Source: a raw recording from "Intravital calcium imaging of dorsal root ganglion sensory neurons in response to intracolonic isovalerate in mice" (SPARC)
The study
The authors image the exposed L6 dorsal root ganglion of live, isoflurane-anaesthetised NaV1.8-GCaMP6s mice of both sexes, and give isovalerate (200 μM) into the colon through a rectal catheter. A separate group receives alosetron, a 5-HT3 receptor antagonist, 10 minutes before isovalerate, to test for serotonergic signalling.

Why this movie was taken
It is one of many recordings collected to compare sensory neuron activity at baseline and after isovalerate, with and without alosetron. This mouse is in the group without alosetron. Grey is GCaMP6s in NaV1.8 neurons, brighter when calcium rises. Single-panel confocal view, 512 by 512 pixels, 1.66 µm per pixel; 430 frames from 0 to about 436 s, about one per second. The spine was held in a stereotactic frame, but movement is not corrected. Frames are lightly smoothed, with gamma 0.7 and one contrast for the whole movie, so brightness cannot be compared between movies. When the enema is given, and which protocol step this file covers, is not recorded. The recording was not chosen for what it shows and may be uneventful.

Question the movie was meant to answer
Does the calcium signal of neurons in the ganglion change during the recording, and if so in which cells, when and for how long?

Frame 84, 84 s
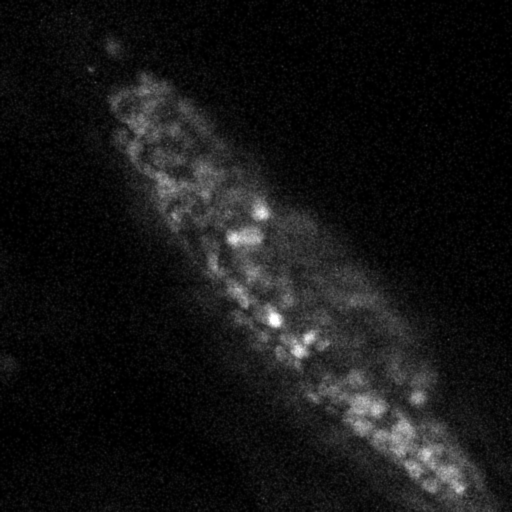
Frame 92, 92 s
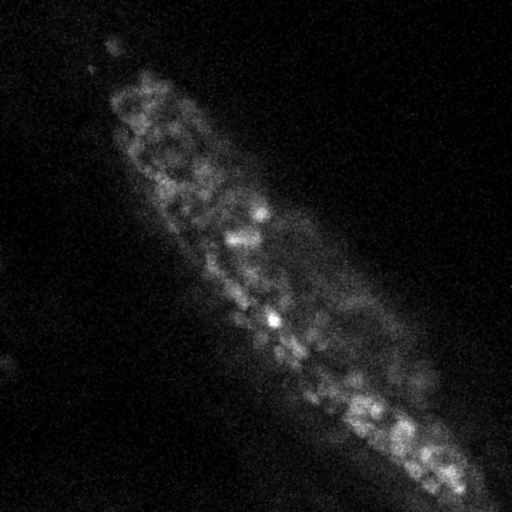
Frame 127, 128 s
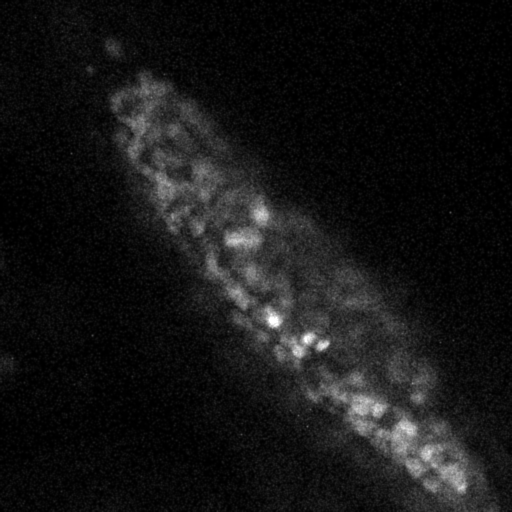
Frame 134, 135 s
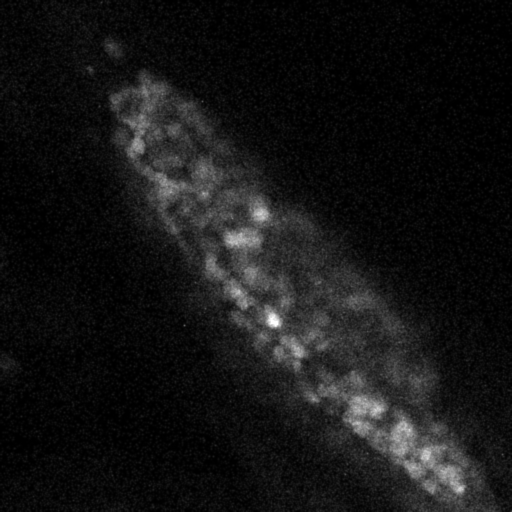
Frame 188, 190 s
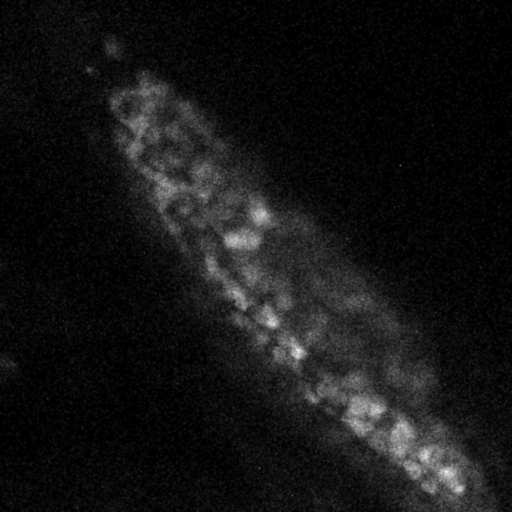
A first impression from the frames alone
One sensory neuron fires like a slow metronome, about every 55 s. The notes place its transients at about 63, 117, 174, 230, 286, 344 and 390 s, so six successive intervals lie between about 46 and 58 s. The contact sheets show it raised at 62, 174, 234, 286 and 391 s and low at most other sampled times. Flank neighbours fire irregularly or not at all. Seven events this even are unlikely from random firing. Inference: either a slow intrinsic cycle (calcium entry, then a long afterhyperpolarisation or pump current) or an ending in a rhythmically active organ. The response grows from weak at 63 s to strong at 230 s without a clear change of tempo, so the clock and the burst size may be set separately. The rhythm spans both shared bursts without an obvious phase reset.

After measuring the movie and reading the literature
One sensory neuron pulses about every 55 seconds
In one living, anaesthetised mouse, one small sensory nerve cell near the spine lit up seven times in a row at nearly even intervals of 49 to 58 seconds, after one extra off-beat pulse, but seven pulses are too few to show whether this is a true clock or the most regular-looking stretch among many active cells.

The tests that would name the cause could not be run: no organ pressure, nerve block, equipment log, enema time or second file from this mouse. What follows is about timing in one cell.

The first reader said that one small neuron fires like a slow metronome. The neuron is real: 8 of 8 events light the same ring-shaped soma at x~261, y~287, and the trace is flat between them. Seven successive onsets from 61 to 390 s are 49-58 s apart, mean 54.9 s, CV 0.06, with none missing.

The record is less tidy than described. The same soma fires off the beat at 45 s, and the file opens on the tail of another event. Including the 45 s event, CV is 0.31, which ranks 4th of 30 cells with at least seven events in six movies. Response size does not grow; it varies 2.4-fold.

Alone, the run would be very unlikely from random firing with a dead time (p below 3e-4 even if any one event may be dropped). But the cell was chosen by eye. When all 30 cells are searched, random firing matches its evenness in 3-5% of runs. Moderately regular firing occurs in 4 of these 30 cells (CV up to 0.31), including this one: two here, and two in another female given alosetron. I count no wider group. None of five other movies shows a 55 s rhythm this even.

Single-frame excerpts did not create the events, but the short record and starting at 61 s do shape the impression of a clock. Motion is an unlikely source: the change is soma-shaped, breathing appears at 3.6 s and its envelope at 33 s, and whole-tissue brightness has no 55 s power. Three measurements are less clean: small tissue and shift extremes one frame before onset, a 53 s peak in the surround, probably spill-over, and a 60 s peak in a bright cell at 261,213. Pooled phases of other cells were weakly uneven (p~0.024), confounded by shared bursts.

A pelvic organ could drive such a cell, as rat L6 bladder afferents follow contractions. But reported rhythms are faster in rat bladder, slower in mouse colon, and somewhat slower and longer in rat uterus. An intrinsic cycle is equally untested.

The nearest opened paper images spontaneous activity in mouse L4 ganglia (PMC11017743). What is left as new is one seven-event run in one L6 neuron. The record does not mention it; the parent paper could not be opened.

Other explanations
These are sources of the even run and sum to about 100%.
1. Chance evenness found by selection among 30 cells, ~35%. For: look-elsewhere p 0.03-0.05, the off-beat event, 4th of 30 on whole-record CV. Against: single-cell tests.
2. Ending in a rhythmic pelvic organ, ~30%. For: rat L6 bladder afferents follow bladder contractions (PMC5739434); rat uterine bursts at 0.76 per min are the right order (PMC10973447). Against: bladder 3.5-8.6 per min is too fast, mouse colon motor complexes in vitro 0.14-0.49 per min are too slow, uterine bursts last ~20 s against 3-7 s calcium events here; no convincing partner cell. No pressure was recorded, so untested.
3. Intrinsic slow bursting, ~25%. For: no clear partner cell, and the intervals across the shared bursts near 84 and 128 s stay 53.8 and 57.1 s (no formal reset test). Against: the 45 to 61 s pair; no membrane recording or nerve block, so untested.
4. Cyclic equipment or anaesthesia, ~8%. For: minute scale; pooled phases of other cells are uneven (Rayleigh p~0.024, n=81), though shared bursts make those events non-independent; the 60 s peak in cell 261,213. Against: no tissue 55 s power. Equipment cycles are not recorded.
5. Motion, focus or breathing beat, ~2%. For: small tissue and shift extremes one frame before onset. Against: soma-shaped, 8 of 8 footprints, total drift ~3 px, no 55 s beat.

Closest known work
Nearest opened: PMC11017743 (opened in part), in vivo GCaMP6s imaging of spontaneous activity in mouse L4 DRG; lidocaine on the nerve blocks 91.9% of CFA-induced activity. Same: method, spontaneous transients in single neurons. Differs: L4, inflamed paw; no interval analysis in the passages read. Left as new: one L6 neuron with seven consecutive events at 49-58 s; not a mechanism.
PMC5739434 (opened, passages): rat L6 bladder afferents in step with contractions. Same: L6, organ-driven rhythm. Differs: rat, spikes, 3.5-8.6 per min.
PMC10973447 (opened, passages): rat uterus in vivo, 0.76 +/- 0.23 bursts per min, 20 s long. Differs: muscle, not afferent.
PMC7040375 (opened, passages): mouse colon motor complexes, 0.14-0.49 per min. Differs: in vitro, slower.
PMC9908980 (opened, passages): DRG synchrony after nerve injury. Differs: synchrony between cells.
PMC6513768 (not opened): colorectal afferents imaged ex vivo.
Ten searches found no minute-scale regular rhythm in one DRG neuron in vivo; full texts outside the open collection were not searched.

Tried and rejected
Rejected: breathing alias or beat as the source (3.6 s; envelope 33 s); whole-tissue brightness at 55 s; another soma supplying events (only the 374 s hump); progressive growth in amplitude.
Not settled: phase locking of other cells (p~0.024, confounded); 60 s peak in cell 261,213; tissue and shift extremes one frame before onset.
Could not be run: organ pressure, nerve block, equipment-cycle check, second file from this mouse, relation to enema time.
Failures: checks failed on a library argument and were rerun as 19-21; a check returned nothing and was replaced by 39, which uses printed event lists, one of them from a more sensitive detector.
Processing: this is one confocal view with no projection by me. The excerpt is 436 s, about seven cycles, so it cannot test a longer rhythm; choosing the run from 61 s on is what turns CV 0.31 into 0.06. Smoothing, gamma and 8-bit scaling affect amplitudes but not event times; the events are also plain in the trace without surround subtraction. Sampling at ~1 s limits onset precision, small against 55 s.

